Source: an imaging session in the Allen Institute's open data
# Two small groups of motor cortex cells follow the water port and the mouth

A mouse was set up to earn water with the activity of one neuron in its motor cortex. It succeeded on 24 trials in a row, then failed on 18 of the next 19. The experimenter's note reads "no learning". Yet the neuron had little to do with either the successes or the failures. Its resting glow was enough to deliver the early rewards, and then the whole image dimmed until the glow fell short.

The accident made a useful experiment. The same cells were watched at rest, through four minutes of steady reward, and through four minutes in which trials continued but water almost never came. The rewarded task recruited one group of cells as the water port withdrew and another as the mouse drank. Both became less active when the rewards stopped, though the focus shifted at the same time. One isolated late success brought their responses back, which shows that they were still visible and able to respond.

## The circuit and the task

The cells lay 120 µm deep in primary motor cortex, at the top of layer 2/3, in a four-month-old male mouse. This layer combines input from sensory cortex and thalamus and passes it to the deeper neurons that command movement. A two-photon microscope recorded calcium-dependent fluorescence, an indirect sign of firing, 58 times a second. The records name neither the indicator nor the labelled cell type. In all, 250 putative neurons showed measurable activity during the task. Fractions below refer to these active cells, and response sizes are percentages of resting fluorescence.

In this brain-computer interface task, one "conditioned neuron" drives a motorised water port. Each trial begins with the port withdrawing, followed 0.18 s later by a tone. Whenever the neuron's brightness exceeds a fixed threshold, the port steps towards the mouth. If it arrives within 10 s, a lick releases water. In published work on this task, mice improved within minutes, the conditioned neuron's response grew about 2.2-fold by trial 40, and most neighbours changed little (Daie and colleagues, 2026, preprint).

This session held about two minutes of rest with no stimuli and, some six minutes and two brief false starts later, 43 complete trials lasting 8.4 minutes. Everything measured here comes from that one session in one mouse.

## The conditioned neuron won without changing

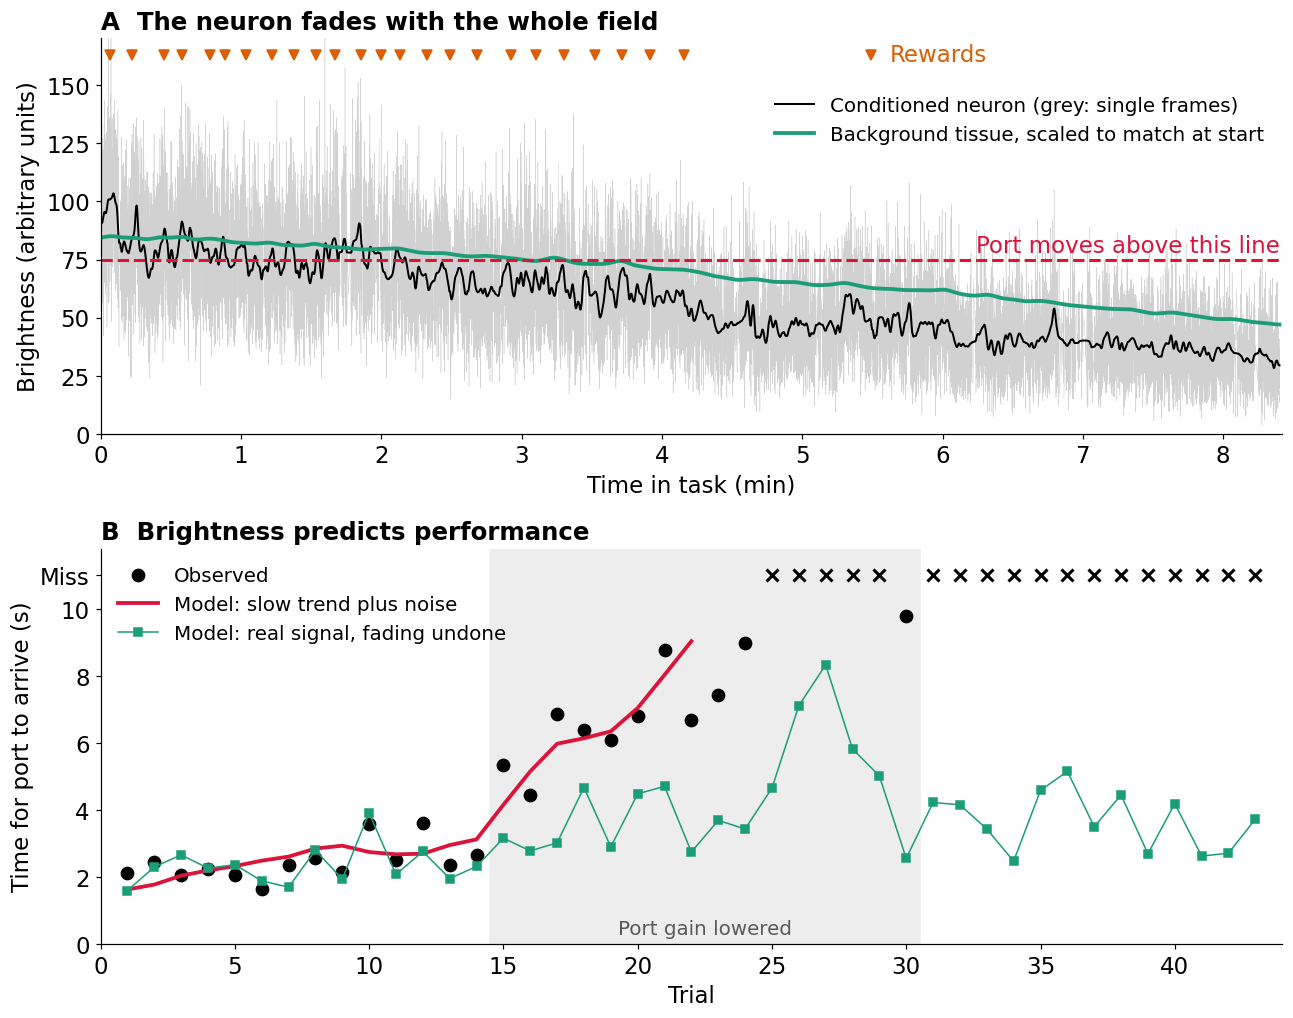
Over the first 14 trials the port arrived in a median of 2.4 s. That looks like skill, but the threshold sat below the cell's resting brightness. At rest, with no task running, the cell was already above threshold in 74% of frames (it starts the task near or above the dashed line in panel A). In a model of the port fitted to this session, its resting activity, scaled to the brightness of those early trials, also delivers the port in 2.4 s.

The cell did not respond to the start of a trial: it changed by 1%, well within chance, and this did not grow over the rewarded trials. About 86% of the frame-to-frame variance in the control signal was measurement noise. The port typically received its isolated drive pulses about 50 ms after a blip lasting a frame or two, far too brief to be a calcium transient.

An artificial signal containing only the cell's slow brightness trend plus random noise reproduces the outcome of 40 of the 43 trials (red line in panel B, ending where it starts to miss). The real signal does barely better, at 41. One observation leaves room for a small neural contribution. The cell was 9% brighter in the last second before the port arrived. Much of this is expected, since the port tends to arrive after any upswing: signals shifted in time give about 5%, and sometimes 10%.

The likely consequence is that the circuit had little to learn from. Reinforcement can single out a neuron only if reward depends on what that neuron does, and here water came almost regardless.

## The neuron then lost because the image faded

Between the first and last half-minute of the task, all 250 cells dimmed, by a median of 47%. The neuropil, the mesh of axons and dendrites between them, dimmed by 42%. The conditioned neuron lost 60%. It exceeded threshold in 54% of frames during trials 1–14, in 24% during trials 15–24, and in 2.5% thereafter.

Two other events hastened the collapse. At trial 15 the port was made less sensitive, and median arrival time over the next ten trials was 6.8 s. During trial 25, the first miss, the focus jumped, and it only partly recovered a minute later. Restoring the port's sensitivity, and later raising it further, did not help, because the recorded threshold never moved.

The neuron kept fluctuating throughout. Relative to its own brightness, its variation beyond noise was about 10% at rest, 10% in the early trials and 9% at the end. With the dimming of the surrounding tissue undone, the model turns 17 or all 18 of the misses into successes, depending on the correction used (green line in panel B). The cell's extra loss of brightness could reflect focus or some fall in steady firing, but the failures need no neural explanation.

The cause of the fading is unknown. It accelerated over time and was nearly absent during rest, when the tissue lost about 1%. That fits ordinary bleaching poorly. Gradual loss of the water between lens and window is one guess.

## Trial-start cells respond after a reward and hardly at all after a miss

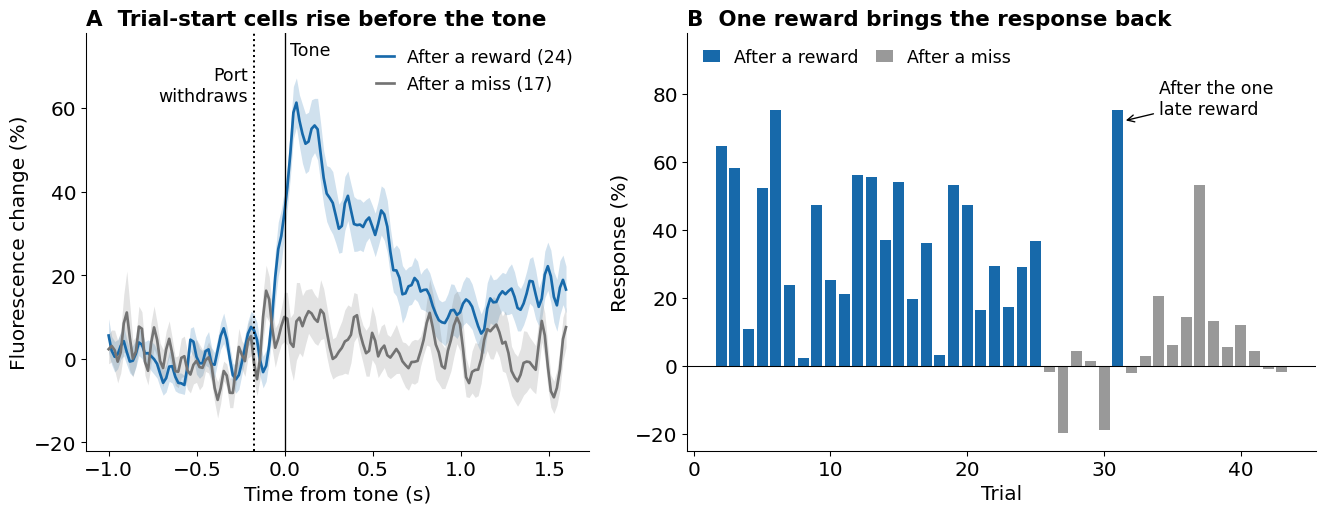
Seventeen cells, 7% of the population, were activated at the start of trials in the rewarded period. Chance would give two or three, and rarely more than six. Their response was brisk, peaking about 60 ms after the tone and halving in roughly half a second. Individually they were unreliable. The typical cell gave a clear transient on one trial in five, and the best on four in five.

The tone cannot be what sets them off. Their fluorescence began to climb about 0.1 s after the command to withdraw the port and had reached half its peak by the time the tone began (panel A; shading shows standard errors).

The response depended on how the previous trial had ended. After a reward it averaged 36%, or 30% on trials not used to identify the cells. After a miss, with the same tone, it averaged 5%, which was not distinguishable from zero.

Lost focus could have produced this difference, since the jump dimmed these cells by about 20% relative to their surroundings, against 5% for the typical cell. Trial 30, the lone late success, argues against that (panel B). At the start of the very next trial the group responded by 75%, matching its best early response. Ten of the 17 cells took part, against 5% of the other cells. One trial later the response was gone again. Neuropil contamination does not explain the response, and allowing for brain movement trims it only from 36% to 32%.

The simplest mechanism is sensory. After a success the port pulls away from right beside the face, whereas after a miss it had covered at most about half the distance. In the published version of the task, a pole on the port touches the whiskers, and whisker stimulation is known to activate motor cortex (Mayrhofer and colleagues, 2019). These cells may register the withdrawal, or a quick facial movement it provokes. Recent reward and a nearby port always went together here, so the two cannot be separated.

The withdrawal was not their only trigger. About two-thirds of the group's large bursts came at other times, mostly while the brain was shifting, a sign that the mouse was moving. One reached about 70% after five straight misses, 11 s before the late reward, while other cells equally sensitive to focus rose far less. The group also rose by 53% at one trial start after a miss, and by 46% at the late reward itself. These cells may therefore follow movement or alertness more generally, and need no reward to fire.

## Drinking cells follow the mouth and outlast the licks

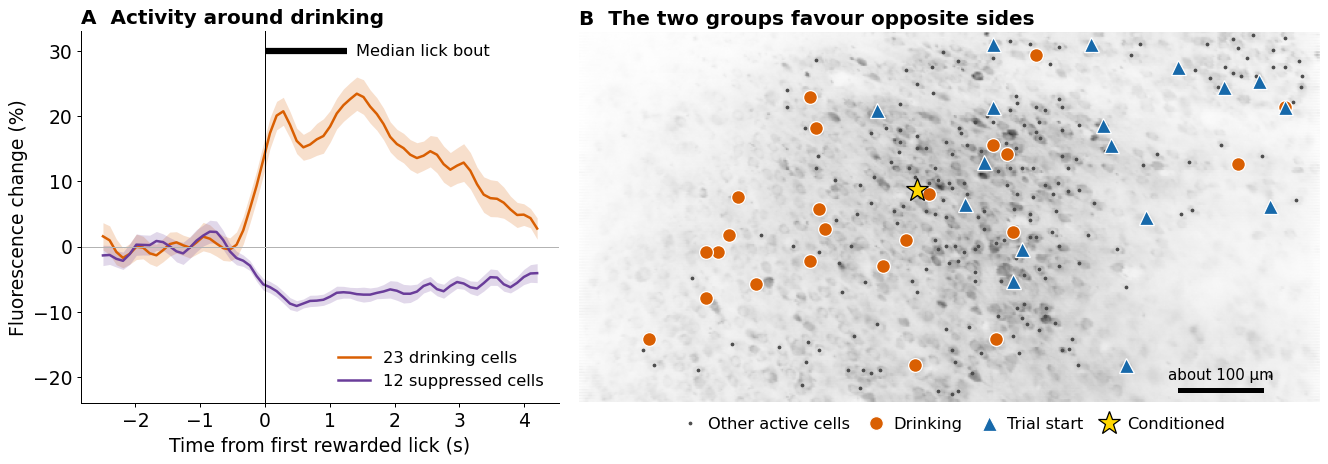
A second group, 23 cells or 9%, became active during drinking, while 12 cells were suppressed (panel A). Only one cell belonged to both the drinking and the trial-start groups. The drinking cells began to rise about 0.3 s before the tongue first touched the port. Over the next couple of seconds they averaged 18% above their earlier level, or 16% on trials not used to identify them. The typical cell gave a clear transient on one reward in three.

These cells followed the act of drinking more closely than the opportunity to drink. The mouse usually licked about half a second after the port arrived, but on six trials it waited more than a second. On five of those six, the group stayed near baseline during the wait and rose only with licking. Trials with more licks tended to have larger responses (rank correlation 0.45). The cells did nothing when a trial timed out, and their response showed no trend across the 24 consecutive rewards. At the lone late reward they rose by 14%, close to their usual amount.

A bout of licking ran at about seven licks a second and lasted a median of 1.3 s. The cells stayed fully active for about 0.6 s after the last contact and took a little over a second to fall halfway. Licks went unrecorded for two seconds between trials, but the tail also followed the ten bouts that clearly ended before that gap. Single calcium transients in this field halved within about 0.2 to 0.3 s, so a slow indicator is unlikely to account for all of the tail.

Neurons in the tongue and jaw region of motor cortex are known to encode licking (Mayrhofer and colleagues, 2019). The early rise here plausibly accompanies opening the jaw and extending the tongue. The tail may reflect swallowing, mouth movements that miss the sensor, or the reward itself.

## One good cell marks the drinking period almost as well as 250

The most informative cell distinguished moments of licking from other moments with a score of 0.79 on held-out trials, where 0.5 is chance and 1 is perfect. All 250 cells together reached 0.83, ten random cells 0.65, and the neuropil alone 0.81. The conditioned neuron, at 0.51, carried no usable information about licking.

Much of this reflects knowing the stage of the trial. A faint non-neural background signal, which dropped at each reward and was subtracted from the cells, scored about 0.7 by itself. Telling licks from pauses after the reward was harder: the population and the neuropil each scored about 0.7, and the best single cell did little better than chance. Individual cells thus seem to signal a drinking episode more than its licks, as their long tail would predict.

## The two groups favour different territory

Trial-start cells and drinking cells overlapped in the middle of the field but leaned towards opposite sides (panel B of the figure above). Their centres were roughly 285 µm apart, against about 60 µm when cell identities were shuffled (p < 0.001). The distances are approximate, because the scale had to be inferred. The separation held among the most clearly identified cell bodies, and in the neuropil. During drinking, neuropil brightened by about 6% in the quarter of the field on the drinking cells' side and changed by under 1% elsewhere. At trial start it brightened most on the opposite side.

Proximity by itself meant little. During rewarded trials, cells 40–80 µm apart had an average activity correlation of 0.02, and cells more than 320 µm apart 0.01. Sharing a role mattered much more, with correlations of about 0.13 within each group. Once the average task responses were set aside, trial-start cells still correlated at 0.10, as expected if they share an input or track the same variable movement. Drinking cells fell to 0.06, barely above the 0.04 between the groups.

Other work places whisker motor cortex about 1.4 mm from the midline and tongue and jaw motor cortex at about 2.6 mm (Mayrhofer and colleagues, 2019). This field was nominally at 1.5 mm. It might span part of the transition from whisker to mouth territory, but that is a guess, since its orientation is unknown and no map was made.

## Without reward, activity moves partway back towards rest

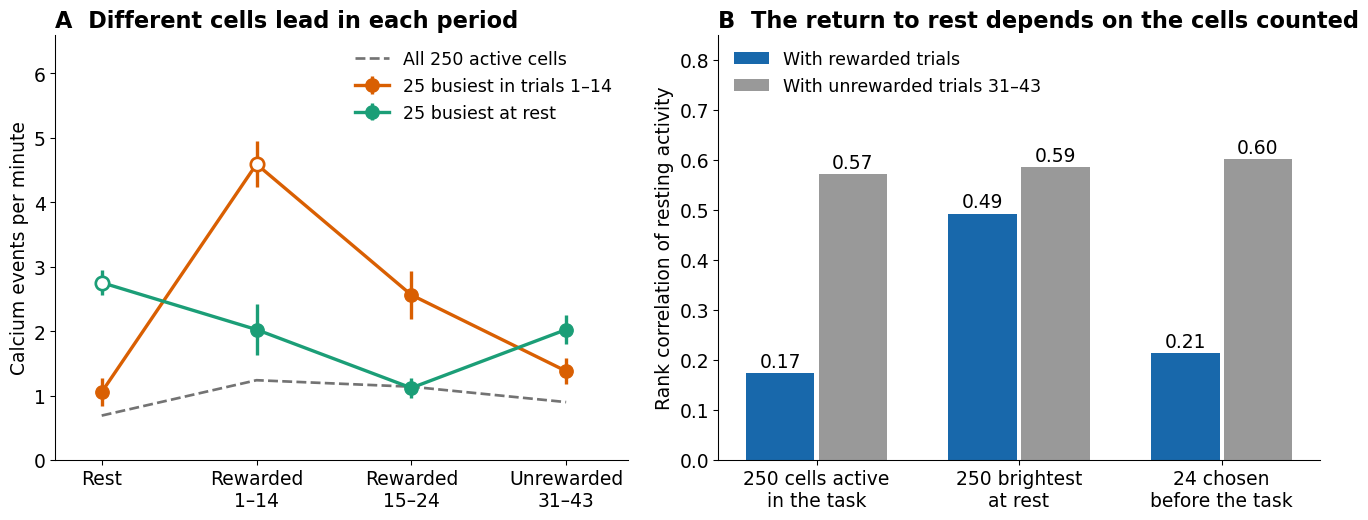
Large calcium events were rare. With detection made equally difficult in the bright and dim periods, the average active cell produced about 0.7 events per minute at rest, 1.2 during rewarded trials and 0.9 during the final unrewarded stretch.

The rewarded task also changed which cells were active (panel A; open circles mark the period in which each set was chosen). The 25 busiest cells of trials 1–14 remained busy in trials 15–24, at 2.6 events per minute. The same cells produced about 1 at rest, and 1.4 once rewards had ended. The 25 busiest cells at rest behaved differently, dropping to 1.1 in trials 15–24 and recovering to 2.0 without reward. The two task groups were not evident as teams at rest. Their internal correlations were then 0.03 and 0.01, no higher than the 0.03 of arbitrary pairs.

Across the active cells, resting rate predicted the late unrewarded rate better than the rewarded rate (rank correlations 0.57 and 0.17, panel B). Picking cells for their activity in the task exaggerates this gap. Among the 250 brightest cells at rest, the values were 0.59 and 0.49, a difference at the edge of chance, and the average rate barely fell when rewards stopped. In 24 cells chosen by the experimenter before the task, the size of fluctuations gave 0.60 and 0.21, though so few cells are not decisive. The direction is consistent, but the size of the return is uncertain.

Focus is a serious rival here, because the late focal plane happened to resemble the resting one. In the first unrewarded minute, when the focus was further off, the pattern was no closer to rest than it had been during reward. The later contrast did survive among active cells whose brightness relative to their surroundings stayed stable.

One plausible mechanism is a change in what drives the layer. During reward, the nearby port, the movements of drinking and the accompanying arousal would supply input to a particular set of cells. Without them, each cell's rate may again be governed by its own excitability and the ongoing input it had at rest. Whether the mouse had lost interest or simply had nothing to lick is unknown, since no pupil or body measurements were available. It had not given up entirely: when the port did arrive on trial 30, it licked within half a second.

## What this session adds

This session says little about whether the mouse could learn to control a neuron, because reward was first nearly automatic and then nearly unreachable. It does show a patch of upper motor cortex in which small, partly segregated groups mark the port's departure and the act of drinking. Those groups were much quieter at rest, so resting activity would have been a poor guide to finding them. Their task responses lapsed when the rewards ended and returned with a single success, as expected of cells that follow what the mouse feels and does.

